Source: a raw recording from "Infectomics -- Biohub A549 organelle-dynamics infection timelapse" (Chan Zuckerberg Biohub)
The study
An archive of live A549 human lung adenocarcinoma cells carrying fluorescent reporters, filmed over time by combined label-free and light-sheet microscopy, with or without virus. With this marker there are 45 dengue fields (five wells) and 9 uninfected control fields (one well).

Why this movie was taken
It is one of the dengue fields (MOI 5), not chosen for what it shows, so it may be uneventful. Left panel: fluorescence; green = G3BP1 (cytosolic; gathers in stress granules), magenta = pAL40, a viral infection reporter. From general knowledge, not the record, such sensors are anchored in the endoplasmic reticulum and move into the nucleus once cut by the viral protease. Right panel: label-free phase of the same field, one plane. 67 frames, 30 min apart, 5 h to 38 h after infection (taking the archive's 'hours post perturbation' as the first frame); virus addition is not filmed. 0.227 µm per pixel. Fluorescence is a projection that may not span the cells' whole depth, with gamma 0.7 and fixed contrast; the brightest parts can saturate. Bleaching, drift and focus are uncorrected. Fields of one well can overlap.

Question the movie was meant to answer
Do the distributions of G3BP1 and the infection reporter, and the cells' appearance in phase, change during dengue infection, and if so when and in which cells?

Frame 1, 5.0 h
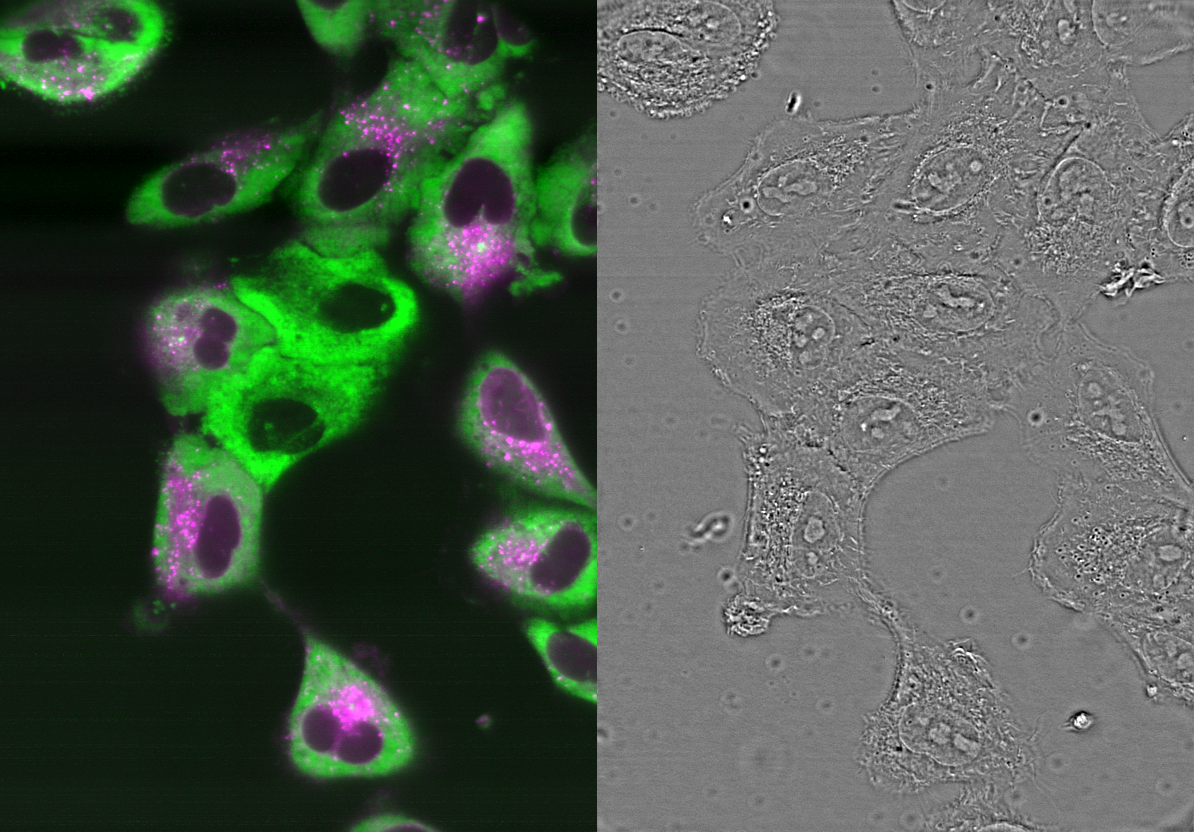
These A549 lung epithelial cells hold two readouts of a dengue infection that should still be early. Dengue RNA is known to be translated and replicated on endoplasmic reticulum membranes, where the viral NS2B-NS3 protease cuts the polyprotein; the pAL40 reporter, if it works as such sensors usually do, would then be released into the nucleus, which a similar ER-anchored sensor shows from about 8 h (PMC9640912). G3BP1 reports the host side: when translation initiation stalls, for instance after PKR senses double-stranded RNA, it condenses with untranslated mRNA into stress granules, a response flaviviruses often suppress.

At 5 h the cells look unstressed. G3BP1 is spread through the cytosol and largely excluded from nuclei, with no clear field of granules; a lone bright spot amid the reporter cluster in a couple of cells is not enough to call one. The reporter sits mostly in puncta beside the nucleus, more like vesicles or aggregates, probably endolysosomal, than a smooth ER network. Two adjoining G3BP1-rich cells show almost none, so they may be unable to report infection. The elongated cell at the side edge has the haziest nucleus, but uninfected nuclei reach nearly the same level and G3BP1 is raised over it too, so baseline leak or overlying cytoplasm explains it best. In phase, the cells are well spread, with intact nuclei and distinct nucleoli, and show no obvious cytopathic damage.

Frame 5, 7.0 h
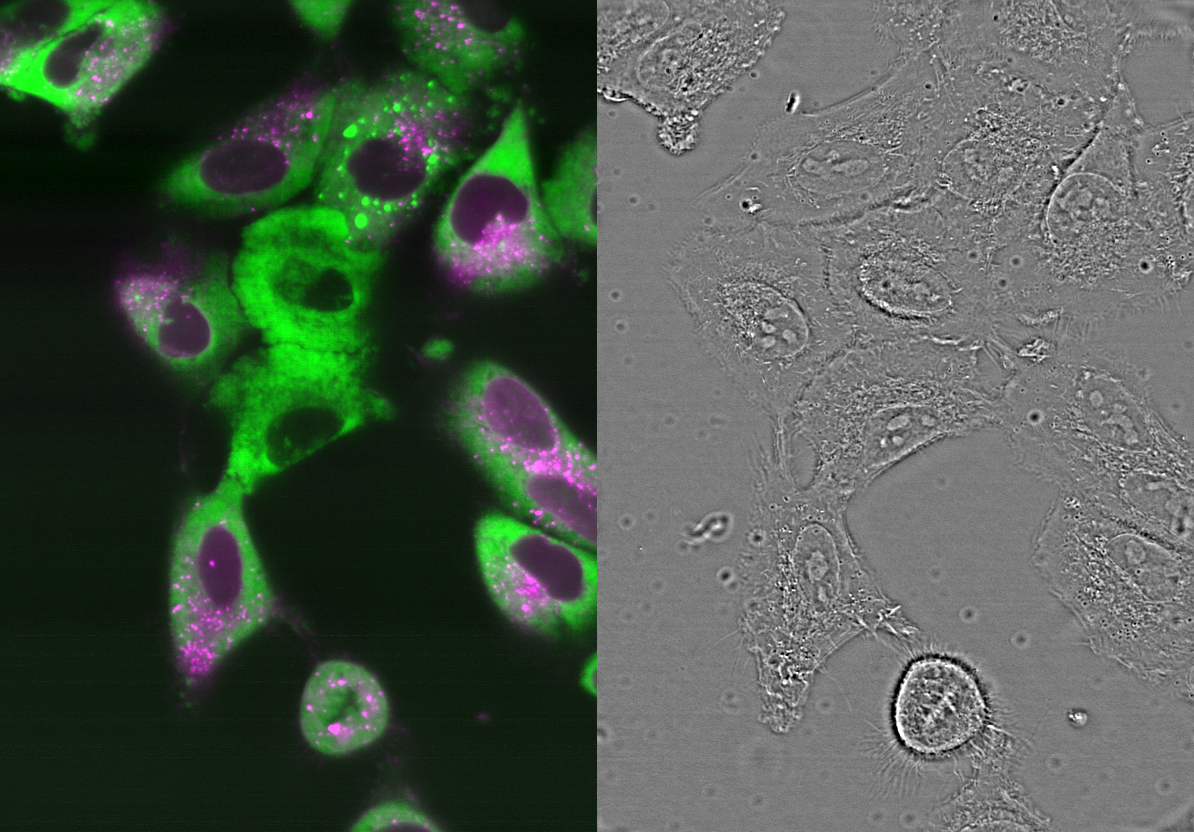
One cell in the upper group has now mounted a stress-granule response. Its G3BP1 is still diffuse at 6.0 h, condenses into many cytoplasmic foci by 6.5 h, and sits in fewer, larger bodies by 7.0 h, as expected if granules fuse and keep recruiting G3BP1 and stalled mRNA. Viral double-stranded RNA activating PKR is a plausible trigger, but this cell's reporter remains mostly in cytoplasmic puncta without a strong nuclear signal, so infection is unproven. Its neighbours keep diffuse G3BP1, arguing against a stress shared by the whole field.

The lowest full cell has entered mitosis: between 6.5 and 7.0 h it rounds up on retraction fibres, and phase shows a central bar, probably chromosomes near metaphase. G3BP1 is excluded from that region, while the reporter breaks into scattered spots; this is cell-cycle rearrangement rather than evidence of cytopathic damage.

The elongated cell at the side edge, now seen to hold two abutting nuclei, keeps its nuclear reporter haze, making a passing focus artefact less likely. That haze and the weaker one in several other nuclei still lie close to the levels of uninfected cells, too weak to call cleavage.

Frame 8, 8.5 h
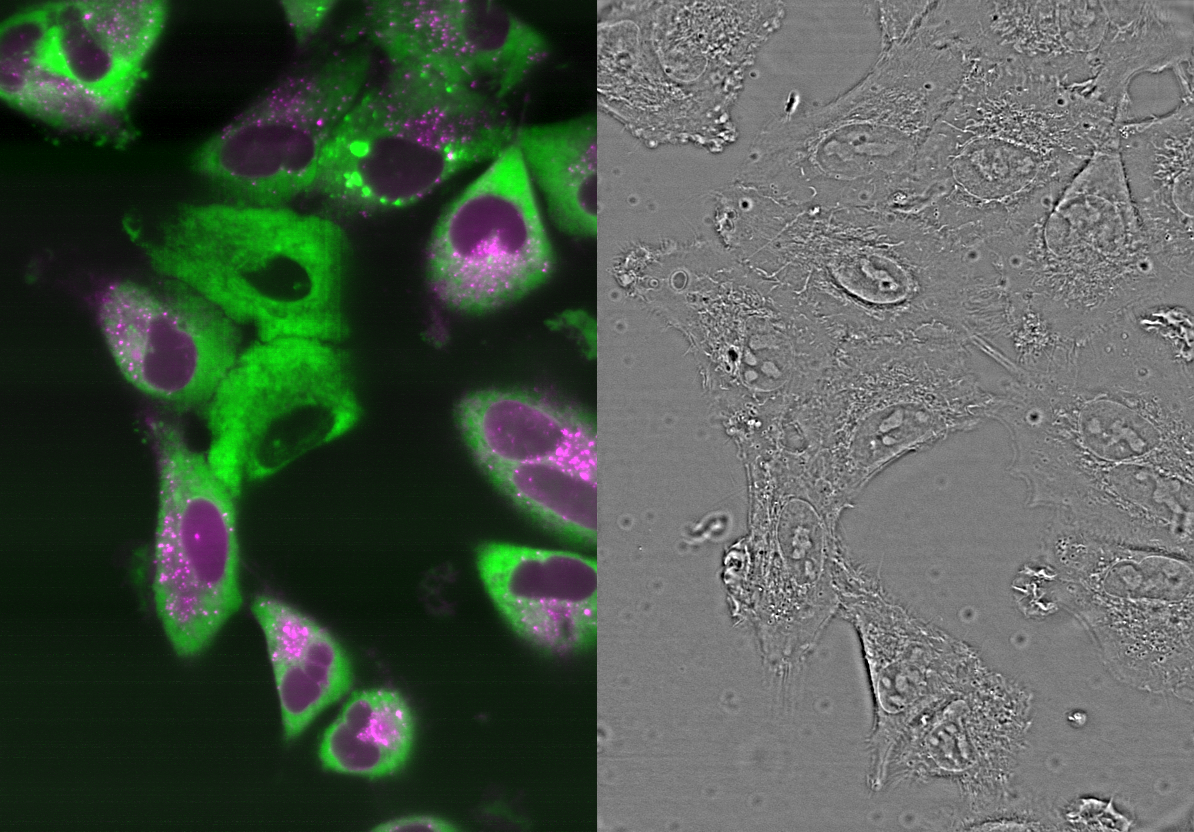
The dividing cell completed mitosis normally: between 7.0 and 7.5 h it split into two daughters, which are spreading side by side by 8.0 h. Their lobed nuclei again exclude G3BP1, and the reporter puncta have regathered beside them, as expected when organelles recluster after division. The daughters' nuclear haze is weak evidence of cleavage, since mitosis may itself let reporter into the re-forming nuclei.

The stress-granule cell has kept its response for about 2 h. Its many foci give way to a few large bodies beside the nucleus, fitting fusion or growth at the expense of smaller ones. Neighbours stay diffuse.

A spindle-shaped cell joined to the reporter-poor pair begins to bleb at 7.5 h and is covered in blebs by 8.0 h, with G3BP1-containing cytosol filling them; by 8.5 h it has respread, with only a small cluster left at one margin. This recovery argues against apoptosis and suggests actomyosin contraction. Its nuclear reporter has nearly doubled since 7.0 h while nuclear G3BP1 stayed constant, so extra cell thickness is an unlikely cause. It now exceeds the brightest nuclei of uninfected fields, making it the best candidate for early cleavage.

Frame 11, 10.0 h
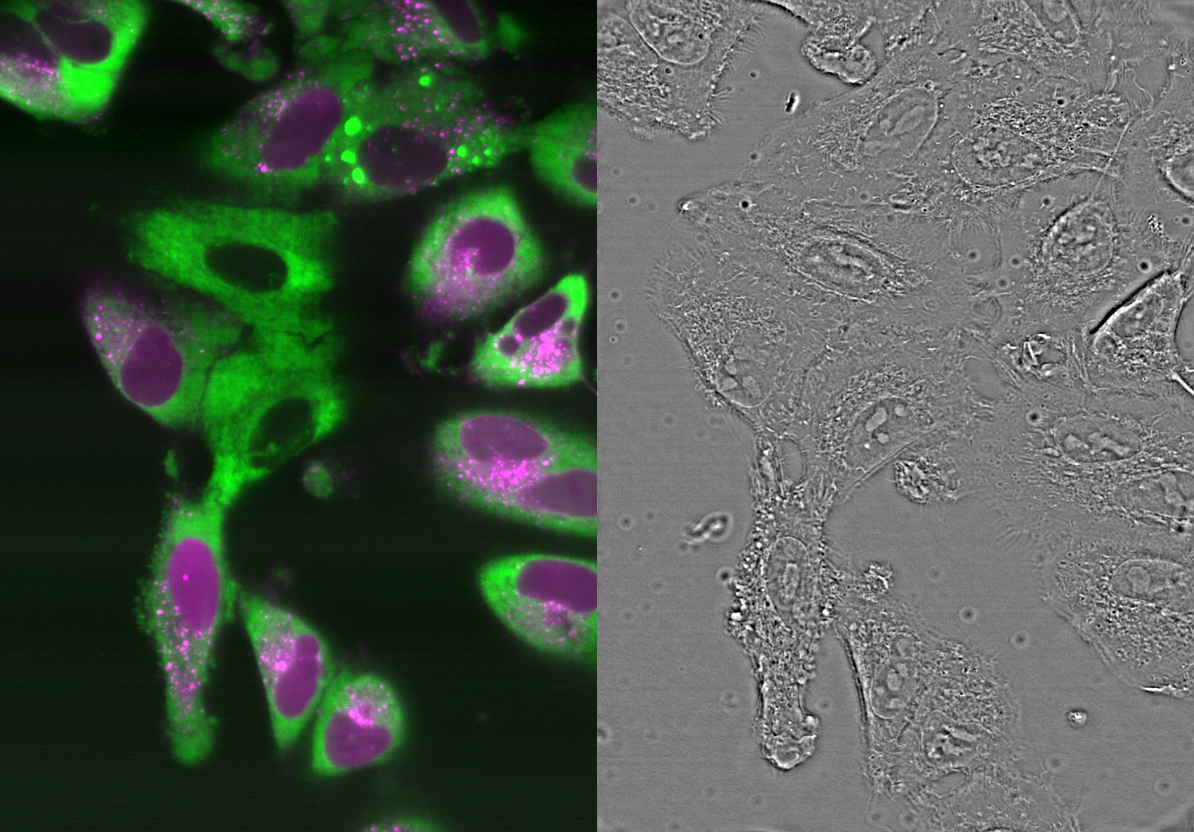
The stress-granule response is sustained but still confined to one cell, now for about 3.5 h. Its G3BP1 bodies remain dynamic: beside the nucleus they form an elongated chain at 9.0 h and separate, rounded bodies by 10.0 h, consistent with liquid-like condensates that touch, merge and relax. Its nucleus remains among the dimmest for the reporter, so nothing yet ties this response to viral protease.

The spindle-shaped cell's blebbing is recurrent. It narrows into a blebbing tail at 9.0 h, widens at 9.5 h while still blebbing, then elongates again, probably through repeated actomyosin contraction. Its nuclear reporter keeps climbing through these shape changes while nuclear G3BP1 stays low and flat, so accumulation in the nucleus, as cleavage would cause, fits better than cell thickening. The upper neighbour of the stress-granule cell also has a slightly brighter nucleus at 10.0 h, still within the range of uninfected cells and so needing persistence.

A compact cell has crawled in from the side by 10.0 h, carrying abundant reporter puncta and round, marker-poor bodies near its nucleus, either vacuoles or nuclear lobes.

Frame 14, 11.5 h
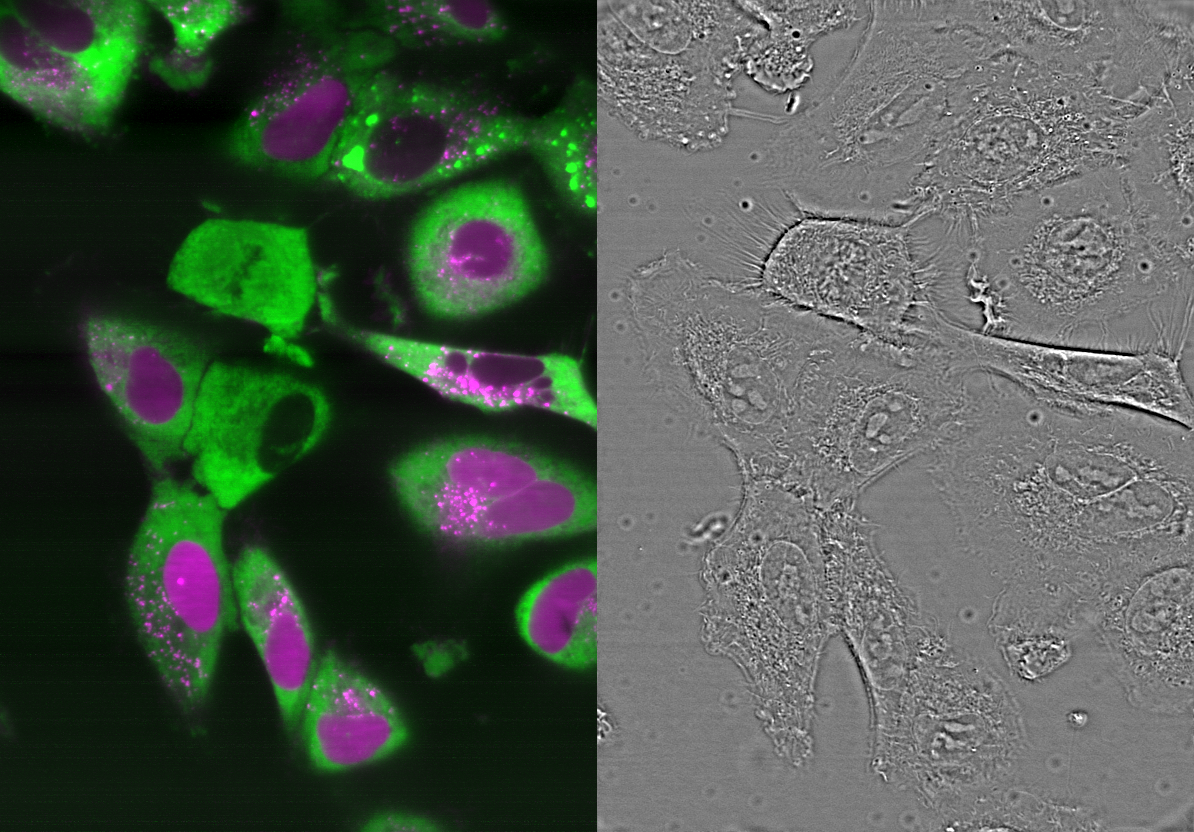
A second cell has abruptly switched on a stress-granule response. The cell at the field's edge, next to the first responder, keeps diffuse G3BP1 through 11.0 h, then carries many foci of mixed size by 11.5 h. Assembly within one 30 min interval fits cooperative condensation of G3BP1 with mRNA released from stalled ribosomes. The first cell has held its granules for about 5 h, and most other cells stay diffuse, so the trigger still looks cell-specific. PKR sensing of viral RNA remains plausible, but the first cell's nucleus is still dim for the reporter.

The upper of the two reporter-poor cells enters mitosis between 11.0 and 11.5 h: it rounds up on retraction fibres, and G3BP1 now fills the former nuclear area except for an irregular central bar, probably congressing chromosomes.

The first responder's upper neighbour keeps its raised nuclear reporter, and the cell with two abutting nuclei also looks brighter there, possibly early cleavage. The spindle-shaped cell, still blebbing at 11.0 h, respreads by 11.5 h.

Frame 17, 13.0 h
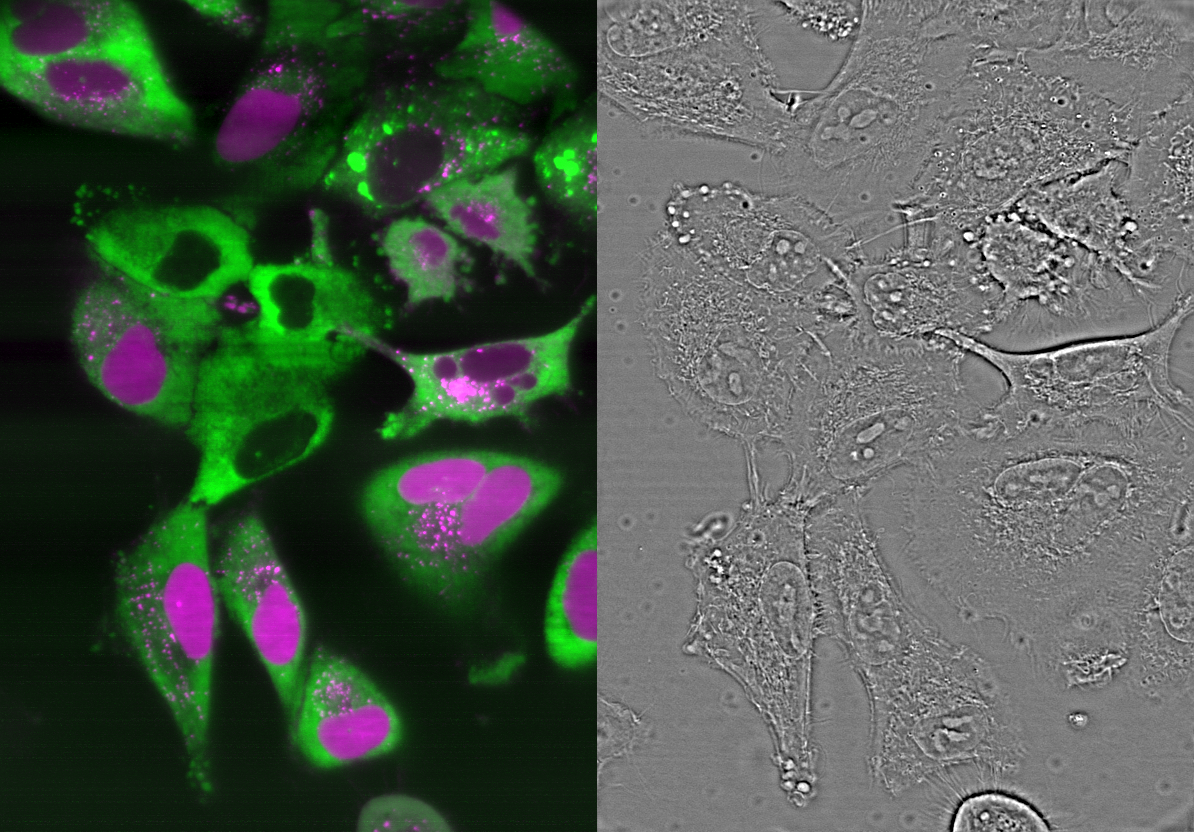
Cell division dominates this interval, so the culture is still cycling. The reporter-poor cell divided between 11.5 and 12.0 h; its daughters bleb while respreading, and their nuclei exclude G3BP1. The round cell below the first granule responder is in mitosis at 12.5 h, when its nuclear reporter has dispersed through the cell, and by 13.0 h it is two daughters that have the haze back in their nuclei. Such rapid recovery suggests a soluble, importable reporter pool, whether cut by protease or not. A third cell at the lower edge has rounded up by 13.0 h, probably for mitosis.

Nuclear reporter now looks stronger in the spindle-shaped cell, the binucleate cell and the earlier pair of daughters. None of these forms obvious granules, while the first responder holds its granules at about 6.5 h with a dim nucleus. Viral suppression of granules could explain this split, but so could unrelated triggers. The second responder's foci have merged into larger clusters.

The compact cell's round bodies carry a nucleus-like faint haze, favouring nuclear lobes or micronuclei over vacuoles.

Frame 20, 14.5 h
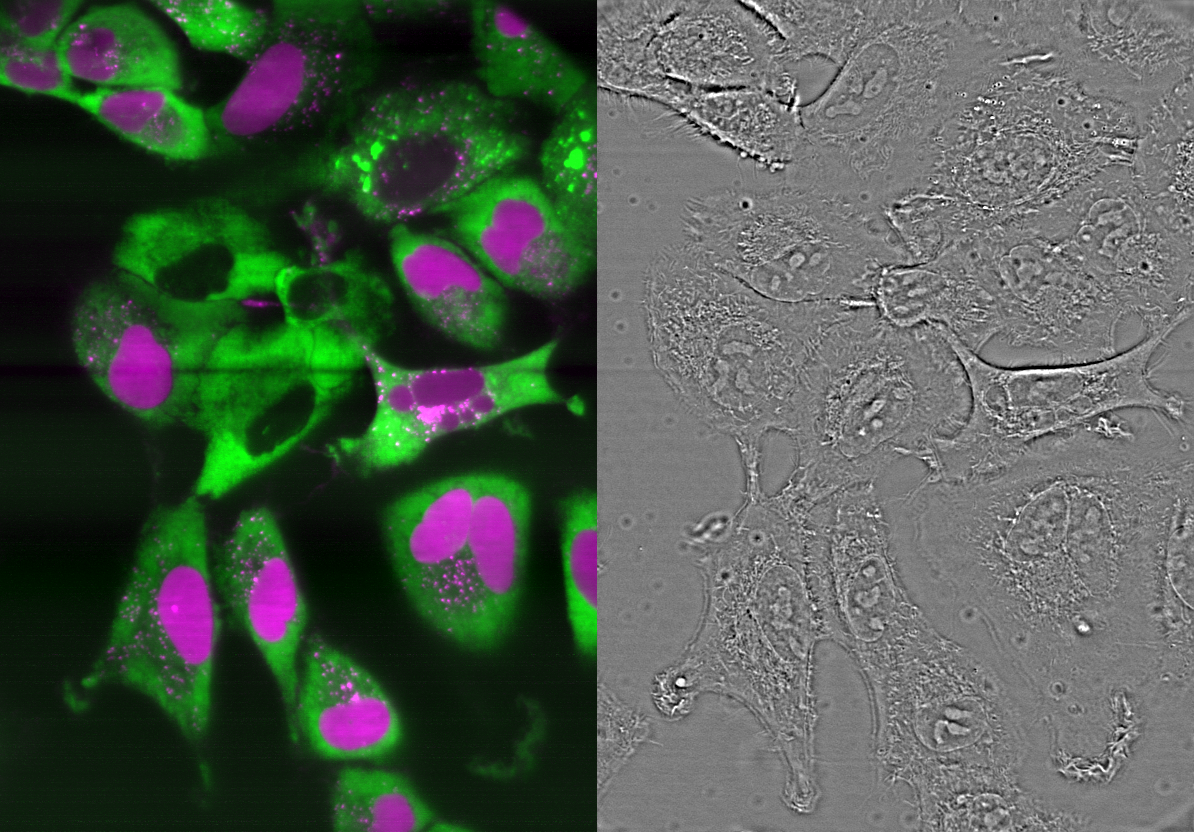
The culture is still cycling, and mitosis again redistributes the reporter. In the upper corner group, the lower cell's nuclear reporter becomes patchy at 13.5 h. By 14.0 h it stands as two small rounded bodies, and its upper neighbour has also rounded on retraction fibres with dispersed reporter. Four nuclei occupy the group by 14.5 h where two were in view at 13.0 h, so both cells have probably divided. These nuclei are refilling, which again fits a soluble pool re-entering after the envelope re-forms. The rounded cell at the lower edge also flattens by 14.0 h with nuclear reporter restored, probably after division.

The daughters below the first granule responder have respread with strong nuclear reporter, persisting from 13.5 h. Cleavage may contribute, but import of a pre-existing pool after mitosis remains possible.

The first responder's large G3BP1 bodies give way to smaller clustered foci, about 8 h into its response. This suggests partial disassembly or fragmentation, perhaps as some translation resumes, though focus could contribute. The second responder retains its clumps, and nuclei bright for the reporter still coincide with diffuse G3BP1.

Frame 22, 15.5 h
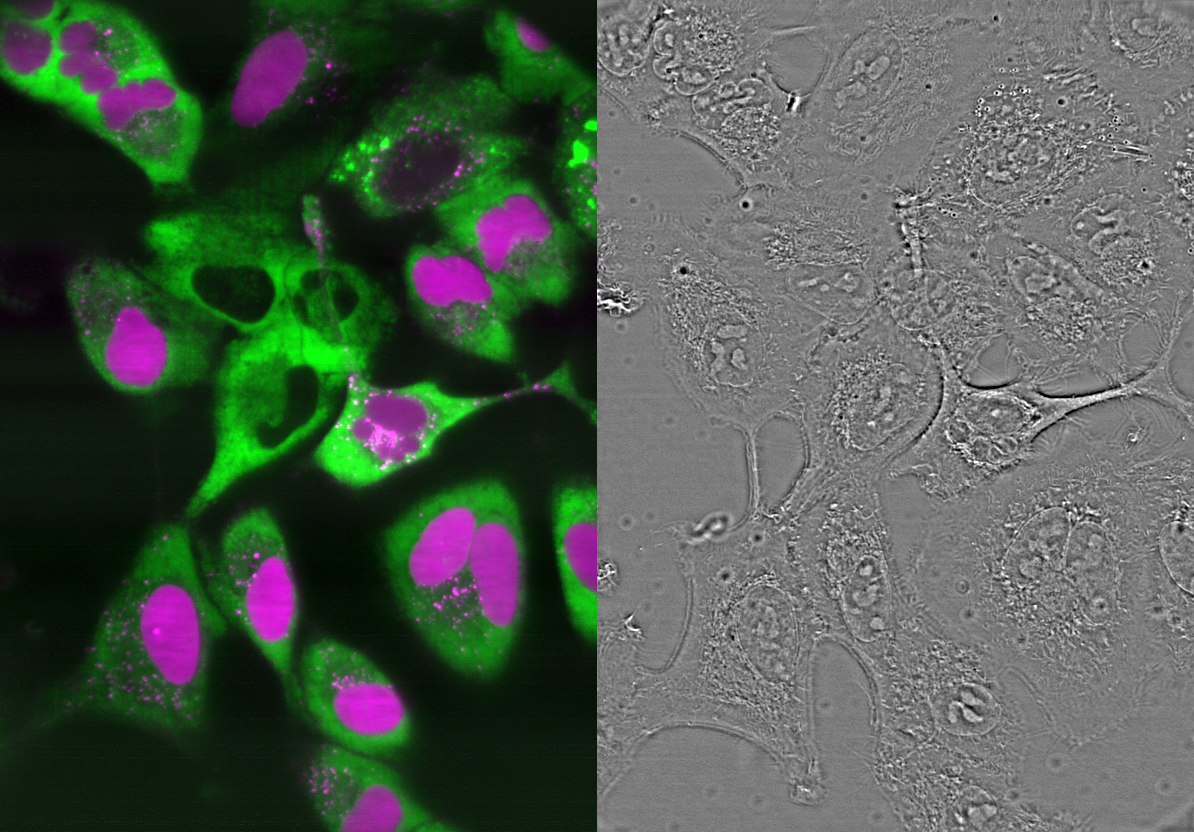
The first granule responder appears to be coming out of its stress response. Its G3BP1 foci become smaller and dimmer from 14.5 to 15.5 h, about 9 h after onset, which supports gradual disassembly over a momentary loss of focus. Its nucleus remains dim for the reporter, while phase shows more round, refractile vesicles beside it, perhaps lipid droplets or vacuoles. The second responder, partly out of view, still holds bright clumps.

The upper corner group has respread, and reporter now fills its lobed nuclei evenly, as expected if import completes after division. Elsewhere strong nuclear reporter persists through the interval in non-dividing cells with diffuse G3BP1. This fits protease cleavage better than a transient change, but does not prove it.

The compact cell is contracting: its body shortens while one arm thins into a thread carrying a line of reporter puncta, probably vesicles left in a retracting tail. A second thin, reporter-bearing arm crosses over the adjoining reporter-poor cell, passing above its nucleus without dividing it.

